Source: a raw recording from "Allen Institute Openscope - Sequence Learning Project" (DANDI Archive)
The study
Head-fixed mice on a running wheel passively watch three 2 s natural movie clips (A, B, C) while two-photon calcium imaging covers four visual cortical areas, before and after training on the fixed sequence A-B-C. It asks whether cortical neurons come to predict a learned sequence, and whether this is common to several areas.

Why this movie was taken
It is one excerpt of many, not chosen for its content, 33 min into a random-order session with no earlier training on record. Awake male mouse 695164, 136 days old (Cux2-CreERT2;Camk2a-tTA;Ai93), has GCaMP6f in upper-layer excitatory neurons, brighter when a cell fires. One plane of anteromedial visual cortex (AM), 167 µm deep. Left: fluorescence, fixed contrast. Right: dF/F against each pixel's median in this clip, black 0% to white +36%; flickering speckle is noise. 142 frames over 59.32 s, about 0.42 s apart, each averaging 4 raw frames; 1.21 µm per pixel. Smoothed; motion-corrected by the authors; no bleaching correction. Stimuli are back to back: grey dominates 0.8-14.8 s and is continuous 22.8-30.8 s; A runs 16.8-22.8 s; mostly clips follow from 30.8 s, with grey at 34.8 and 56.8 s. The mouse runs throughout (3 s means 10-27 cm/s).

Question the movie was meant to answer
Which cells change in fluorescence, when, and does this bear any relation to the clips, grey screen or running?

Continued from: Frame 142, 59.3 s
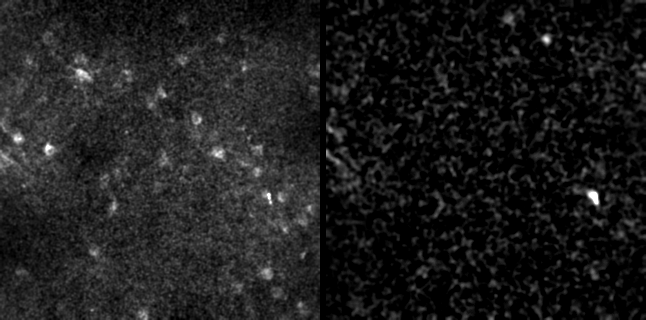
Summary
Upper-layer pyramidal neurons in AM fire sparsely: spikes admit calcium, GCaMP6f brightens, and the signal usually fades within one or a few 0.42 s samples once a burst ends. Some cells fire in grey: the clustered cell bursts hard at 3.8 and 5.0 s, an upper-edge cell at 5.0, 27.3 and 29.9 s. Others follow clips. In clip A, the left-edge cell fires early and the right-edge cell about 1 s in, most clearly from 7.2 to 8.0 s and 37.0 to 37.9 s. In clip C, a lower right-edge soma fires about 0.9 s in (15.6, 33.7, 43.8, 49.6, 51.7 s), and a star-shaped cell follows at 16.0 and 34.1 s. An unseen left-edge neuron and a lower-right neuron burst together, with calcium in their dendrites, at 15.1 and 53.4 s and more weakly at 31.1 s. A central cell and a beaded structure stay active for two to three seconds near 54-56 s. The network is quietest in grey, notably 23.1-25.7 s.

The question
Largely answered for a few cells. The left-edge cell rises in all ten showings of clip A, though only by about 10% in three, and in neither grey, B nor C. The right-edge cell peaks 0.8-1.2 s into eight of nine showings of A, and also as some other stimuli end. The lower right-edge soma fires 0.8-1.0 s into all five complete showings of C and hardly otherwise. Shuffling the stimulus order rarely reproduces these preferences (about 1% of the time or less for each, uncorrected for the twenty signals tested). The unseen neuron responds early in some showings of B and C, never clearly in A. The clustered cell, upper-edge cell and beaded structure show no reliable link. Running spans everything, so it explains none of this, although its gain effects are untested. In a recording of the same field eight days later, after training and with the mouse still, the cell at the left edge again fired only in A (five of seven showings) and the one at the lower right edge only in C (two of eight).

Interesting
1. The dim left soma fires within 0.4 s when A follows grey (7.2, 10.9, 37.0 s) and when B does (31.1 s), but hardly when A follows A. It may adapt to recent images. Confidence is moderate, because it also fires when A follows B at 55.1 s but not at 40.8 s. Sorting all session onsets by the preceding stimulus would test this.

2. The left-edge and lower-right neurons burst together at 15.1, 31.1 and 53.4 s while most neighbours stay flat. They may share input. Confidence is low to moderate: all three follow clip onsets, and the left-edge neuron also fires alone. Whole-session correlation within each stimulus, then paired recording or two-photon stimulation, would test this.

3. A small beaded structure is active for one to three seconds near 10, 20, 27 and 55 s, in clips and in grey, and mostly without a nearby soma. It could be a dendrite of another neuron or a locally driven segment. A z-stack with sparse labelling would trace its parent.

4. Two of the brightest somata, at left and upper left, never rise here. Brightness does not mean they cannot fire: the upper-left one burst through its dendrites twice in the later recording. High expression or resting calcium remains likely; lifetime imaging would separate these.

